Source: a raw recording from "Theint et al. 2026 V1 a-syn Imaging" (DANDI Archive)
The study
Lewy body dementias involve alpha-synuclein aggregates in cortical neurons and impaired visual perception. The authors injected primary visual cortex (V1) of Thy1-jRGECO1a mice with alpha-synuclein pre-formed fibrils, which seed aggregates, or a control solution, and imaged the awake mice through a cranial window over the following months, with a black screen or drifting gratings.

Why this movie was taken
It is one of many recordings collected to follow spontaneous and visually evoked activity. This is mouse 594, head-fixed, 5 months after injection, black screen, no stimulus; the file does not say which injection it received. Two-photon imaging of upper layers of V1. Left: jRGECO1a fluorescence, brighter when neurons and their processes fire; it does not report aggregates. Right: same field, dF/F against each pixel's 30th percentile in this clip, black 0% to white +60%, so falls below baseline are not shown; faint flickering grain is photon noise. The clip is 59.6 s from a longer recording: 150 frames, 0.4 s apart, each averaging 4 raw frames at 10 Hz, which blurs fast events. Pixels 1.1 µm, each panel about 410 µm wide. Frames were rigidly aligned; motion in depth remains, bleaching is uncorrected.

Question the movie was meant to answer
Which cells or regions change in fluorescence without a visual stimulus, when, how often, and together or separately?

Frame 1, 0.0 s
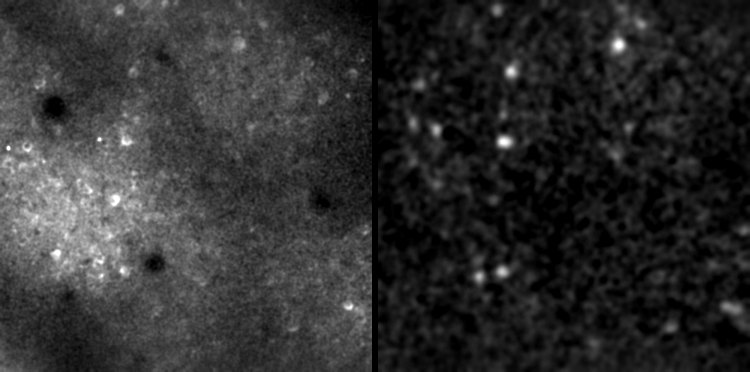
This is a patch of upper-layer primary visual cortex in an awake mouse, where Thy1 drives jRGECO1a mainly in excitatory pyramidal neurons. When such a cell fires, calcium enters through voltage-gated channels and the sensor brightens; pumps and buffers then clear the calcium. In lightly anesthetized Thy1-jRGECO1a mice, V1 signals halve in roughly 0.11-0.18 s [PMC6181368], so closely spaced spikes sum into one transient, but a short burst can vanish between two of these 0.4 s frames. Cell bodies appear as small rings because the sensor is largely kept out of the nucleus, and the haze between them is neuropil, the mixed dendrites and axons of many cells. The round dark holes are probably blood vessels running down through the plane. With the screen black, activity should come from recurrent cortical input, thalamic drive and arousal or movement. The recording asks how that activity is shared among cells; it cannot show aggregates, and the injection is unknown.

At the start, the network is sparsely active. Roughly a dozen soma-sized spots stand above baseline, the strongest near +60%, and several coincide with ringed cell bodies, while the neuropil stays near baseline. Some of the brightest somata show no rise, so resting brightness, which also depends on expression and optical access, is not activity. One frame cannot tell whether the active cells fired together or are at different stages of decay.

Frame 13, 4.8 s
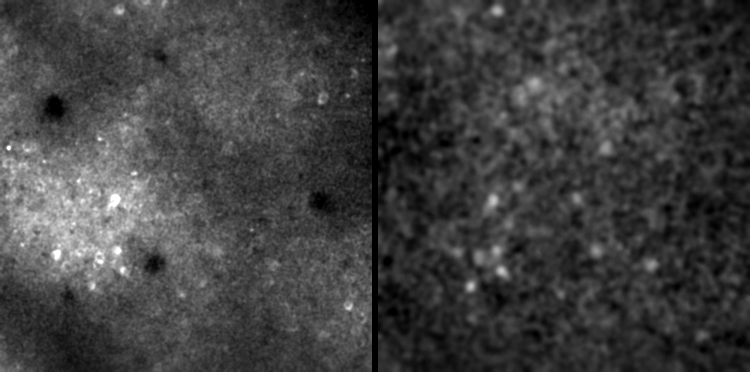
The excitatory cells fire in short, staggered bouts, and beneath them the whole patch shifts between quieter and more active states. The three strongest somata of the first frame had largely faded within 0.8 s, when others had risen. A neuron just below the upper-left vessel stayed bright from 0.8 to 2.0 s, then fell by 2.4 s, probably as a short burst was cleared, while one near the top edge kept returning.

The neuropil rose modestly at 2.4 s and sank at 3.2 s while two neighbouring cells near the lower-right corner still fired. It was about 11-12% below baseline at 3.6 and 4.0 s, then rebounded across the field to about 12% above it by 4.8 s, together with a cluster of somata in the brightest patch. Shared synaptic input pausing and resuming, as in the slow cortical fluctuations of quiet wakefulness, could explain this. Illumination or focus is a weaker explanation: steadily bright somata hold their brightness through the swing and the same rings and vessels stay visible.

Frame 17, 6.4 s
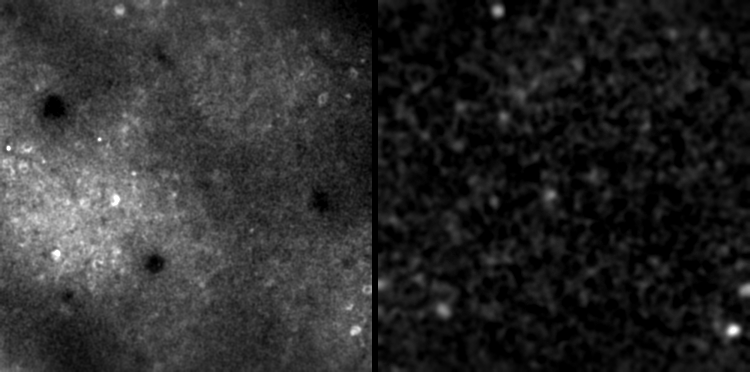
The patch slips back from its raised state toward a middle level. Neuropil is still highest at 5.2 s, about 13% above baseline, and declines step by step through 5.6 and 6.0 s to only a few percent above baseline at 6.4 s. A gradual fall over 1.2 s fits shared synaptic drive easing off. Slight in-plane movement during the 5.2 s average is possible, since some active spots look drawn out, but ringed cells and vessels keep their places and forms, so a focus change is not needed to explain the decline. Rings at the left of the brightest patch stand out better again as the haze over them sinks.

Individual cells still follow different time courses. Two central somata and one farther up peak together at 5.6 s and largely fade by 6.4 s, a brief coincidence that fits co-firing. The top-edge neuron stays raised throughout. Near the lower-right corner, neighbouring somata become active from 5.6 s and remain bright as the neuropil dims, so repeated firing there is plausible.

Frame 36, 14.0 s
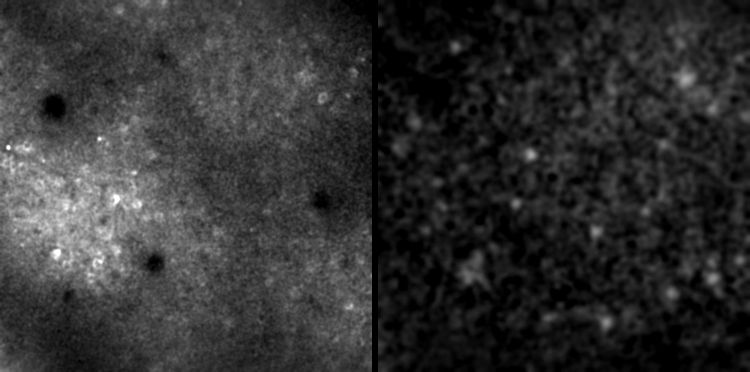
The network keeps alternating between raised and quiet neuropil, while small, changing sets of excitatory cells fire on top. The haze is raised across the patch at 7.6 and 8.8 s, drops from above to about 8% below baseline within one frame at 10.0 s, is still low at 10.4 s, and is up again by 11.6 s; by 12.8 s the upper right stays highest. Vessels and ringed somata look the same across the drop, and steadily bright somata dim less than the haze, so a pause in shared synaptic drive fits better than a focus or illumination change.

The somata follow their own timing. The strong lower-right cell has faded by 7.6 s and lies below baseline at 8.8 s despite raised neuropil, so its bout probably ended; it flares again at 9.6 s. Two upper-right neighbours and another cell near the top edge are bright together at 8.8 s, but not at 10.4 s. The recurrent top-edge neuron returns at 12.4 s; by 14.0 s activity is scattered, including a soma at or beside the earlier upper-right pair. Neuropil level therefore does not predict which cells fire.

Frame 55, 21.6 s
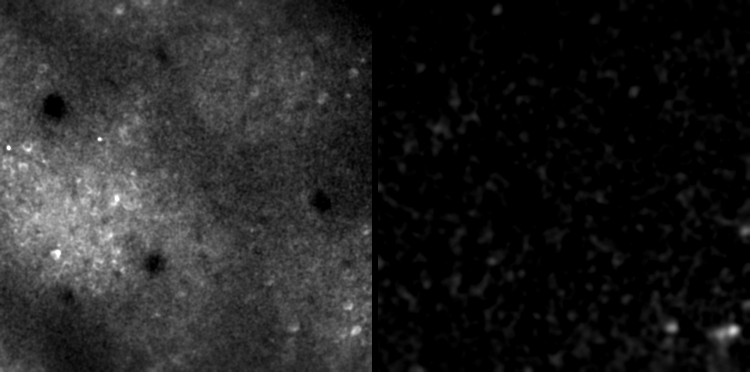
The patch keeps alternating between raised and quiet neuropil, with the haze up at 16.4 and 20.4 s and near or below baseline at 15.2, 17.6 and 21.6 s. At 19.2 s the upper right lags behind the rest, so not every swing involves the whole field evenly, which a change of illumination would not produce. Shared drive waxing and waning remains the likeliest cause.

Different excitatory cells brighten in turn. Three widely spaced somata, two at the right side of the brightest patch and one in the upper right, flare together at 14.4 s over modest haze; the last two are down by 15.6 s. One below the brightest patch follows at 16.4 s, an upper-right cell at 16.8 s, the top-edge neuron and a pair in the brightest patch at 19.2 s, then another upper-right cell at 20.4 s. A lower-right corner neuron is strong at 15.2 s, largely faded at 17.6 s, and bright again with neighbours at 21.6 s. Its fading while the neuropil was equally low argues against a fixed link with the dim state; separate firing bouts are likely.

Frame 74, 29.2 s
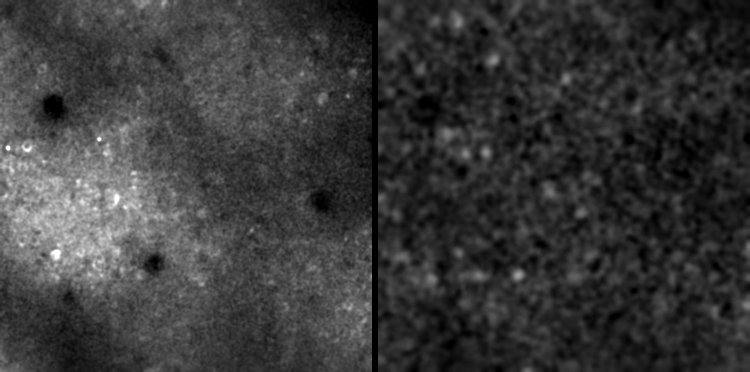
The patch passes through a deep, diffuse dim phase and then recovers, while different excitatory cells light up briefly. Neuropil is below baseline almost everywhere at 22.8 s, especially on the right, reaches its lowest level near 24.4 s at about 11% below, returns by 25.6 s mainly on the left, and is raised across the field by 28.0 and 29.2 s. Withdrawal and return of shared input would fit, and the uneven recovery argues against a simple change in illumination. A small focus change may add to the dimmest moment, when steadily bright somata and upper-right rings also weaken somewhat.

A right-edge cell flares at 22.0 s. A soma beside the lower-middle vessel is strong at 22.4 and 22.8 s, in otherwise dim tissue, gone by 24.0 s and weakly back at 26.8 s, consistent with separate bouts. The lower-right corner neuron fades after 22.4 s, flares at 26.8 and 27.2 s and is down by 28.0 s, again without tracking the neuropil. The top-edge neuron is active on most frames from 22.8 to 27.2 s. By 29.2 s the haze is high but somatic rises are modest, including three below the upper-left vessel.

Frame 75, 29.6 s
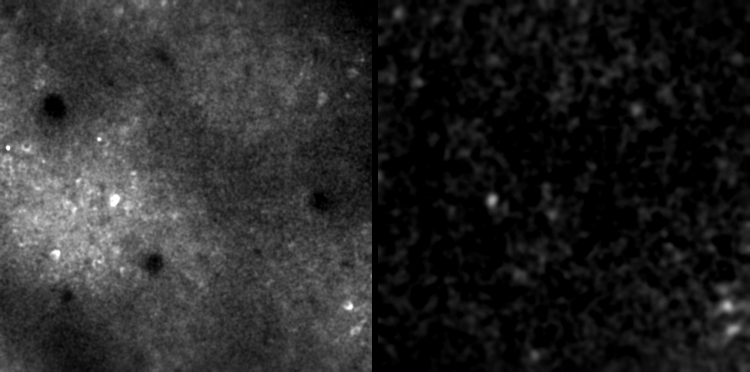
The patch leaves its raised state within a single 0.4 s step, falling by about 7% to near baseline rather than to a deep quiet. The drop is spread over the field and least complete in the lower right. This speed is compatible with calcium clearance: Thy1-jRGECO1a signals in V1 of lightly anesthetized mice halve in roughly 0.11-0.18 s [PMC6181368], and here only part of the raised haze is lost. A brief lapse in shared synaptic input therefore explains it without tissue movement, and the vessel outlines and the ringed neurons at the left edge of the brightest patch stay as they were.

Against that drop, a few excitatory cells become active. Two lower-right corner neurons, faint at 29.2 s, brighten while the nearby vessel and tissue texture do not change, so they probably began to fire. One soma in the brightest patch turns from a faint irregular outline into a compact bright spot, as expected at the start of a burst. The three somata below the upper-left vessel fade with the haze, so their small rises cannot be securely called firing.

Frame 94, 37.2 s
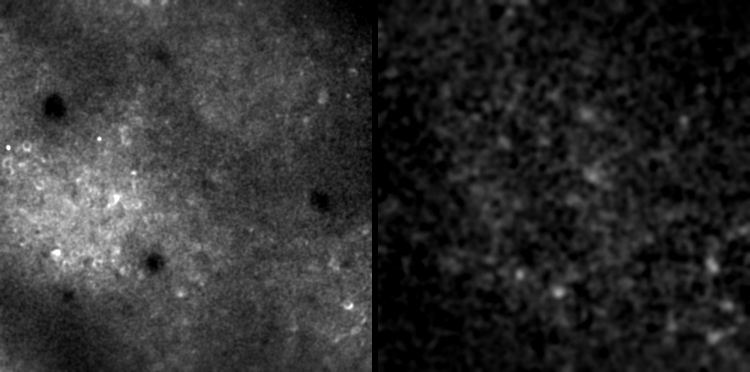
The patch passes through two deep quiet phases separated by its most widespread activity of this interval. As the haze sinks, two excitatory cells at the right side of the brightest patch burst almost alone: one at 30.0 s, joined by a second at 30.4 s, both nearly gone by 31.2 s. Neuropil falls to about 10% below baseline by 32.8 s, is raised across much of the field by 34.8 s, collapses to the same depth at 36.0 s and is back above baseline at 36.8 and 37.2 s. Steadily bright somata do not dim in either trough, so shared input waxing and waning fits; a slight focus change around 30.8 s is possible, when upper-right rings weaken.

A neuron just above the upper-left vessel flares past +60% at 34.8 s, absent at 33.6 s and gone by 36.0 s while the vessel keeps its outline; a short burst is the likeliest cause. Several cells toward the top are up with it. The compact soma in the brightest patch fades after 30.0 s and returns in the same form at 33.2 s, so it probably fired again. A soma below the lower-middle vessel flares at 34.0 s and again from 36.4 s, and by 37.2 s lower-right cells are up too.

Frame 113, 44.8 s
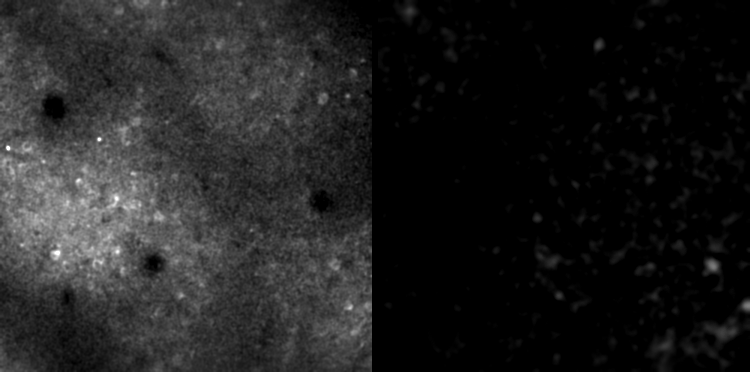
Different excitatory cells take brief turns firing while the neuropil repeatedly rises and sinks. A soma just left of the lower-middle vessel is strong at 38.4 s, over fairly quiet tissue, along with the top-edge neuron. By 39.6 s the haze is raised across the field, and scattered cells in the upper right, brightest patch and lower-right corner are up together. The haze drops back toward baseline at 40.0 s and is raised again at 40.8 to 41.6 s, when another cell near the top flares. Shared drive may help recruit such groups, but their membership keeps changing.

At 42.4 s the haze is at or below baseline over most of the field, yet a soma above the upper-left vessel is bright, probably the cell that flared at 34.8 s. One below the lower-middle vessel, active at 37.2 s, also returns. The soma left of that vessel and a lower-right corner neuron flare by 43.2 s, and a right-edge cell is very strong at 44.0 and 44.4 s. The haze sinks again by 44.8 s, about 4% below baseline, with vessels and left-edge rings unchanged, so waning drive is the simpler reading. One lower-right soma stays bright from 43.2 s, so sustained firing there is plausible.

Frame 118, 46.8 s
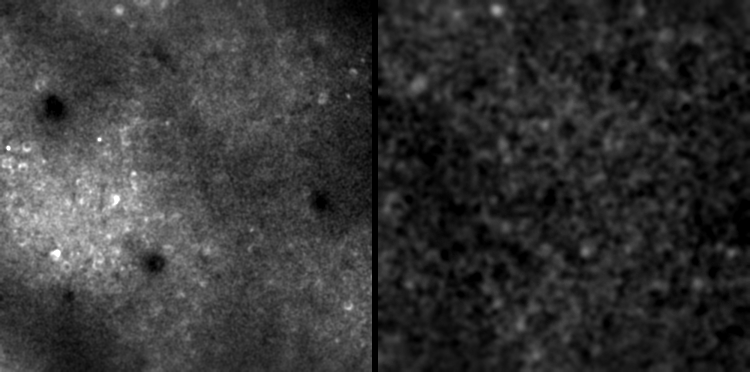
The patch passes through another deep quiet phase, then regains activity in stages. Neuropil reaches about 11% below baseline at 45.6 s, reappears toward the upper left and right at 46.0 s, and is raised across the field by 46.4 to 46.8 s. The left-edge rings are sharp at 45.6 s, while the haze is at its lowest, and they stay so as it returns, so refocusing does not explain the recovery; returning synaptic input probably does.

One neuron near the top builds from 46.0 s to a strong peak at 46.4 s, as expected of a burst, and is gone by 46.8 s. That fits the fast clearance of this sensor line, in which a transient halves well within one 0.4 s frame. The top-edge neuron and the cell above the upper-left vessel are raised at 46.8 s, the latter as a visible ring beside an unchanged vessel. The lower-right soma persists to 45.2 s and has faded by 45.6 s, so its bout of about 2 s has probably ended.

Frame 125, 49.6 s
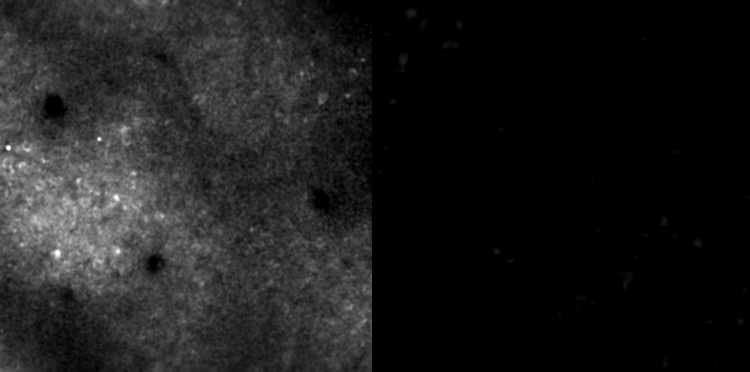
The patch sinks toward baseline, recovers, then falls into its next deep quiet phase. Neuropil declines from 46.8 to 47.6 s while the rings stay sharp, so waning synaptic drive could explain that. It is raised again from 48.0 to 48.8 s, most at 48.4 s, then weakens at 49.2 s.

Two lower-right neurons are involved. The one nearer the right edge is up at 47.6 s, when the haze is low, and the one farther in rises sharply at 48.0 s, peaks at 48.4 s, is still bright at 48.8 s and weak by 49.2 s, a time course that fits continued firing followed by calcium clearance. A soma left of the lower-middle vessel is bright at 48.0 s but not at 48.8 s, when two other cells are up: one at the very top edge, to one side of the recurrent top-edge neuron, and one farther above the upper-left vessel than the recurrent cell there, whose ring is not visible.

At 49.6 s the haze drops by about 11% in one step, below baseline almost everywhere. The left-edge rings and the right-hand vessel keep their form, and steadily bright somata do not dim with the haze, so a widespread loss of shared drive fits better than a depth shift.

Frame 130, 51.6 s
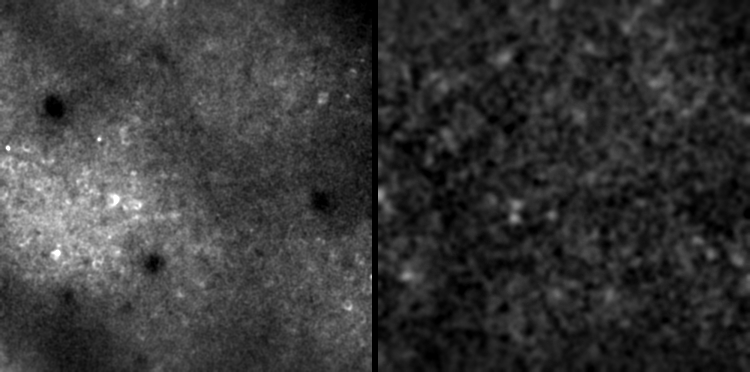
The patch falls a little further and then climbs out of its dimmest phase over about 0.8 s, and a few excitatory cells fire on the returning haze. Neuropil is about 13% below baseline at 50.0 s, the lowest so far, partly back in the left and centre at 50.4 s, and raised across most of the field from 50.8 s. Steadily bright somata hold their brightness through this recovery, so returning shared input explains the rise better than tissue coming back into focus.

The top-edge neuron peaks at 50.8 s and then weakens. A lower-right neuron, visible from 50.4 s, another at the upper margin of the brightest patch and one below the lower-middle vessel are all strongest at 51.2 s, a build-up that fits brief bursts. All three have largely lost their rise by 51.6 s while the haze stays raised, which the quick clearance of this sensor line allows and which separates their bursts from the neuropil around them. Two neighbouring ringed somata in the brightest patch brighten at 51.6 s instead, so they were probably next to fire.

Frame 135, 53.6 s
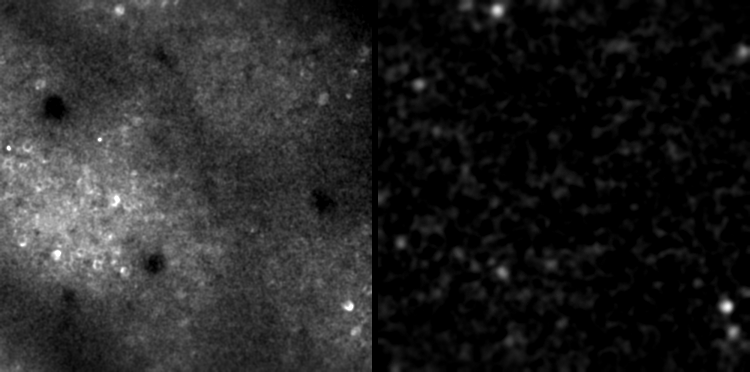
The patch slides from its raised state back to baseline, while a lower-right excitatory neuron builds up activity against the trend. Neuropil is still about 9% above baseline at 52.0 s, stays about 5% above it from 52.4 to 53.2 s, and steps down to baseline at 53.6 s. That last step is modest, and the right-hand vessel and rings show no clear change, so waning shared input is sufficient to explain the slide.

The lower-right neuron appears by 52.8 s and strengthens to 53.6 s, as calcium would accumulate during repeated firing. A right-edge neighbour is bright from 52.4 to 53.2 s and then fades. The soma left of the lower-middle vessel is up at 52.4 s, absent at 53.2 s and back at 53.6 s, while another ringed cell nearby flares only at 53.2 s.

At 53.6 s the top-edge neuron and the cell above the upper-left vessel brighten together, as they did at 46.8 s. The latter's ring appears beside an unchanged vessel, so it probably fired rather than moved into focus. Common input is possible, but two active cells will sometimes coincide by chance; at 42.4 s the cell above the vessel was bright without the other.

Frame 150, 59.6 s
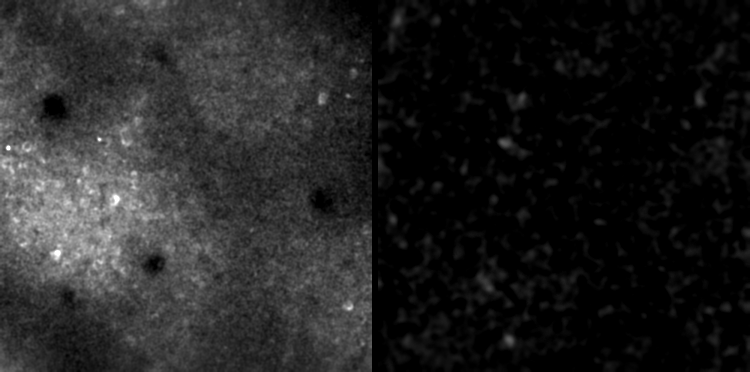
The excitatory cells keep taking brief turns while the patch rises and falls twice more, ending just below baseline. At 54.0 s the top-edge neuron is strong while the cell above the upper-left vessel is silent. At 54.4 s, with neuropil slightly below baseline, three neighbouring somata at the left edge of the brightest patch are up together; at least two were already raised at 54.0 s, and none stands out at 55.6 s, when the haze is raised across the field. Local co-firing is likely. Two adjacent lower-right neurons flare at 56.4 and 56.8 s over low haze and have faded by 57.6 s.

At 57.6 s several cells brighten, including an upper-right neuron, the strongest in the field, and a ringed soma low in the brightest patch. The ringed soma is weaker at 58.4 s with its ring still visible, which fits a burst followed by calcium clearance. The top-edge neuron is up at 56.8 s without the cell above the upper-left vessel, and both are up at 57.6 s. That cell's ring appears only then, next to an unchanged vessel, as expected if it is visible mainly when it fires.

The haze, raised again at 58.8 s, steps down about 6% at 59.6 s. The rings remain in place, so the clip ends in a shallow lull that reduced shared input can explain.

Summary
Excitatory neurons in this V1 patch fired in brief, staggered bouts without a visual stimulus, while the surrounding neuropil repeatedly rose and sank as a sheet. Spikes admit calcium and jRGECO1a brightens, so an isolated soma reports mainly its own firing, while the haze pools many dendrites and axons. About a dozen somata were raised at 0.0 s, and other small sets followed. Neuropil peaked around 5.2, 16.4, 20.0, 29.2, 39.6, 46.8 and 52.0 s, and was lowest around 3.6, 10.0, 24.4, 32.8, 36.0, 45.6 and 50.0 s, a total range of about 25% of its middle level. Waxing and waning of recurrent, thalamic or arousal-related input probably drove this.

The swings are unlikely to be mainly imaging effects. Steadily bright somata scarcely dimmed with the haze, as they would under changing illumination, and rings and vessels kept their form through the sharp drops at 10.0, 29.6 and 49.6 s. A small focus change remains possible near 24.4 and 30.8 s. Single-step falls also suit this sensor line, whose signal halves in roughly 0.11-0.18 s in V1 of lightly anesthetized mice [PMC6181368].

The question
Scattered somata across the field change, mostly for one or two frames (0.4-0.8 s) and occasionally about 2 s, in small groups of changing membership (0.0, 14.4, 30.4 and 57.6 s). The top-edge neuron had about a dozen active episodes, and the lower-right corner neuron about fifteen. Neuropil changes mostly together, with some fourteen rises averaging 4 s apart; separate patches correlated at about 0.85, though recovery was uneven at 19.2 and 25.6 s. In 28 active cells, local signal was almost unrelated to the haze (mean correlation 0.06) or to other cells (0.03). Coherent neuropil over weakly correlated cells is also reported in awake V1 [PMC5519560].

Spike rates and fine synchrony are not resolved: averaging blurs fast events, and the display hides decreases. Whether arousal or movement drove the swings is not recorded, and nothing here indicates which injection was given.

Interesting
1. The top-edge neuron and the cell above the upper-left vessel brightened together at 46.8, 53.6 and 57.6 s, but each was also active alone (54.0 and 42.4 s), and over the whole clip their correlation (0.11) is no better than with one trace shifted in time. A private shared input is therefore not supported. A likelier pair is the cell below the upper-left vessel and one just beneath the top-edge neuron, active together around 0.8-2.0, 23.6 and 54.0 s (correlation 0.78). Confidence is low, because it was picked from many pairs. Test it over the full recording against time-shuffled traces.

2. The lower-right corner neuron flared over both low and raised neuropil (15.2, 26.8, 48.4 and 56.4 s); haze during its strongest frames matched the clip average. It may follow inputs distinct from those dominating the local haze. Confidence is moderate that the timing is independent, low about the cause. Test with volumetric imaging and pupil and running records.

3. Two compact spots, at the left edge and below the upper-left vessel, stay bright from 0.0 to 59.6 s. They saturate the display, so their constancy is not measured. They could be autofluorescent granules or sensor accumulated in lysosomes, as reported for jRGECO1a itself, where it is fluorescent but unresponsive [PMC4846379; PMC6181368]. Confidence is low on identity. Test with unsaturated raw data, spectral imaging, a depth stack and lysosomal staining.

